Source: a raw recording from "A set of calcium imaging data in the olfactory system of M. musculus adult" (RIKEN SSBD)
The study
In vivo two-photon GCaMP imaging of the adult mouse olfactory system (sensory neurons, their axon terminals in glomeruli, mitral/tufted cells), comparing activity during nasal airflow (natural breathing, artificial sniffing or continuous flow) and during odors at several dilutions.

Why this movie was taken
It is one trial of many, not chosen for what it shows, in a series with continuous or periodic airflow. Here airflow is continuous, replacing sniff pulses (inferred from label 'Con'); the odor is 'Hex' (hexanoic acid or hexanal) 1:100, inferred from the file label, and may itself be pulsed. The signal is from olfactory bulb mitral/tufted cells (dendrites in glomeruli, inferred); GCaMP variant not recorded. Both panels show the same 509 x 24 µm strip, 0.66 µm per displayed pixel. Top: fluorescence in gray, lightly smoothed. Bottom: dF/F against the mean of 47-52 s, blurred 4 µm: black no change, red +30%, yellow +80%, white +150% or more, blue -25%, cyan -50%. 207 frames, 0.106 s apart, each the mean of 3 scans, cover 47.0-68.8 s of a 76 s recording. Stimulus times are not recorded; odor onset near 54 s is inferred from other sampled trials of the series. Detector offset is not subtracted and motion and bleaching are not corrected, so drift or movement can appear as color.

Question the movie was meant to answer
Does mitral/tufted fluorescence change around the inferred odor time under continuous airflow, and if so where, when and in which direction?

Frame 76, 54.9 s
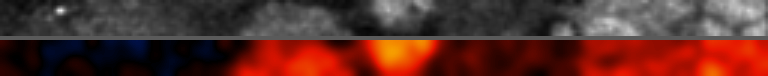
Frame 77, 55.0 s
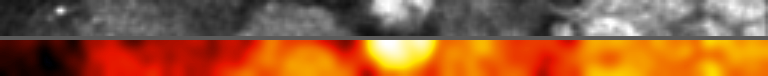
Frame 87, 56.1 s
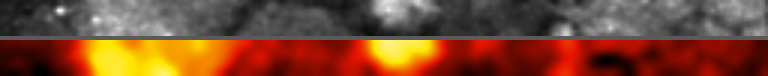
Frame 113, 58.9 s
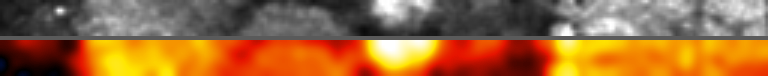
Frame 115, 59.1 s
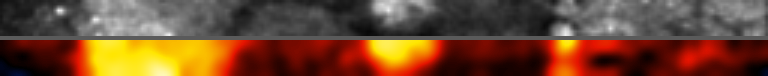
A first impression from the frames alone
One glomerulus starts in step with its neighbours and migrates to near opposite phase within a few pulses. Seen: its first two peaks, at 55.3 and 55.8 s, coincide with the others. It is already rising while they are at their trough at 56.1 s, and it later crests just after their troughs. Its mean level builds while theirs sinks. Inference: the relation is acquired during the train, so a fixed conduction or odor-arrival delay does not explain it. Inhibition recruited over the first pulses, or a strengthening late component, could. Because its floor is high, a small modulation riding on near-saturated calcium could also look inverted.

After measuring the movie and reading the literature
One glomerulus shifts timing during repeated odor pulses
In a living mouse's olfactory bulb, one patch about 95 micrometers wide, probably one glomerulus, brightens with its neighbours on the first two odor pulses and then slides by about a third of a cycle over the next few pulses, in all four trials of this odor.

The cause is untested: these data contain no sensory-axon signal, no block of inhibition, one dilution and one pulse interval. What is seen is a change of timing in one glomerulus-sized territory, in 4 of 4 movies of what appears to be the same field.

During pulses of hexanoic acid or hexanal every 0.6 s, neighbouring territories brighten and dim together. One about 95 um wide starts with them. Its first two crests coincide with theirs; it then slides over about two seconds and settles about a third of a cycle away. All 32 tiles of this territory across four movies are within 45 degrees of the reference early and beyond 90 degrees late, while 0 of 104 bins elsewhere are. 'Near opposite' is therefore too strong during odor, and I withdraw my claim that correcting for indicator decay makes it opposite: that correction cannot change relative phase.

The two periodic-airflow movies add a control the first reader could not see. There the territory follows air pulses in step before odor, shifts during odor, becomes nearly opposite on air pulses after odor (r=-0.84, -0.87), and returns to step a few seconds later, in 2 of 2. The change is acquired and reversible.

A fixed delay fails because the relation changes. Compression of the signal fails because simulated compression leaves late phase near zero, although it can disturb single windows at the transition. The mean level is not the cause: it rises and then falls while the shift stays, and another area builds without shifting. Scan averaging applies equally to all territories.

My best reading, inferred and a little under even odds, is that sustained excitation builds in this glomerulus and each pulse comes to suppress it, most simply through neighbouring glomeruli. In its favour are the near-opposite response to air after odor, an extra crest after the last pulse, and decay about a second slower than its neighbours. Against it are the incomplete opposition during odor, a weak amplitude recovery in the periodic movies, and published evidence that suppression usually follows reduced glutamate input. Block or adaptation of the sensory neurons, or a response that simply advances, remains open.

The nearest paper I opened, PMC8059884, reports glomerulus-specific facilitation, adaptation and suppression over successive inhalations. What may be new is the acquired shift with persistence and recovery on air. The probable source, Iwata 2017, concerns phase coding and could not be opened, so it may already show it. This is one glomerulus, repeatable, and no wider claim is made.

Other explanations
1. Origin in the sensory neurons, about 30%: depolarization block, adaptation or antagonism on each pulse with recovery between pulses. Fits the buildup, extra crest and slow decay; air-driven mechanosensory current could deepen block on clean air. Against: the shift persists as A falls to its pre-odor level (137 and 121 deg at 63.5 s), where block is less expected. Not excluded.

2. Phase advance by a progressively earlier or shorter response (adaptation), about 12%. It fits the smooth advance and an endpoint near 105 deg. Against: 137-176 deg after odor, and A rising before the neighbours' next rise.

3. Strengthening late excitation about 0.4 s after each pulse, about 10%. Fits the double third crest and extra final crest; does not by itself explain dips on post-odor air pulses.

4. Fixed delay or fixed response with slow summation, under 2%: in step first, shifted later, 32 of 32 tiles. A fixed 1.8 s kernel plus slow terms leaves 0.119 (main) and 0.152 (Hex_29) for A against 0.049 and 0.035 with a changing kernel; other territories also improved, so that test is only supportive.

5. Saturation, about 1%. Simulated compression of an in-phase signal gives late leads of -6 to 11 deg, not 105. It did produce spurious mid-transition values (139, 110 deg) with periodic-movie data, so single transition-window phases there are less secure. Clipped pixels in A: 0.015-0.17%.

6. Motion, averaging or contamination, about 1%.

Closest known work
Nearest opened: PMC8059884. Glutamate and calcium imaging of mitral/tufted dendrites; successive inhalations give facilitating, adapting or suppressive responses that differ by glomerulus and odor. Same: glomerulus-specific change over repeated inhalations. Differs: no phase shift acquired over pulses in the passages read.

PMC6597857 (opened): artificial inhalation; phasic suppression is uncommon but occurs, also to clean air. Differs: no switching in the passages read.

PMC4672005 (opened): sniff-locked mitral/tufted responses change abruptly after the first sniff and then resemble lower concentration. Differs: spikes; no reversal in the passages read.

PMC7378796 (opened): mitral and tufted cells lock at different sniff phases; mitral cells use a wide range of shifts with odor. Differs: no pulse-by-pulse migration in the passages read.

PMC6397952 (opened): history-dependent responses to concentration steps. Differs: not pulse phase.

PMC8578712 (opened): mitral/tufted suppression persists with presynaptic inhibition blocked.

Iwata 2017: not opened.

Left as possibly new: a timing shift acquired over about four pulses, persisting on air pulses for about 3 s after odor, then recovering, in one glomerulus.

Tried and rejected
Raw-data handling: frames average 3 scans (0.106 s), about 5.7 samples per 0.6 s cycle, the same for all territories, and light smoothing is spatial, so neither can shift one territory against another; A contains 0 repeated frames and the shift is visible in unfitted crests. The fit returned near 0 deg late for a simulated in-phase signal on A's own envelope and -179 deg for an injected flip. The 21.8 s excerpt covers baseline, odor and 8 s after.

Rejected: constant lag; fixed response plus slow summation; saturation; neuropil (neighbours would pull A into phase); rising mean as cause.

Results against or limiting my reading: deconvolution claim withdrawn; endpoint a third of a cycle; weak late correlation with FG; amplitude recovery weak in periodic movies; double hump not evident in Hex_29; compression can disturb transition-window phases; Hex_32 tiles are already 23-42 deg ahead at 55.6 s; in main A starts about one frame after FG. Motion: spot position SD up to 0.5 px, with 0.24-0.54 px modulation at 0.6 s in Hex_32, too small to reverse a 95 um area, and one registration failed there. Post-odor windows of both continuous movies had no usable rhythm.

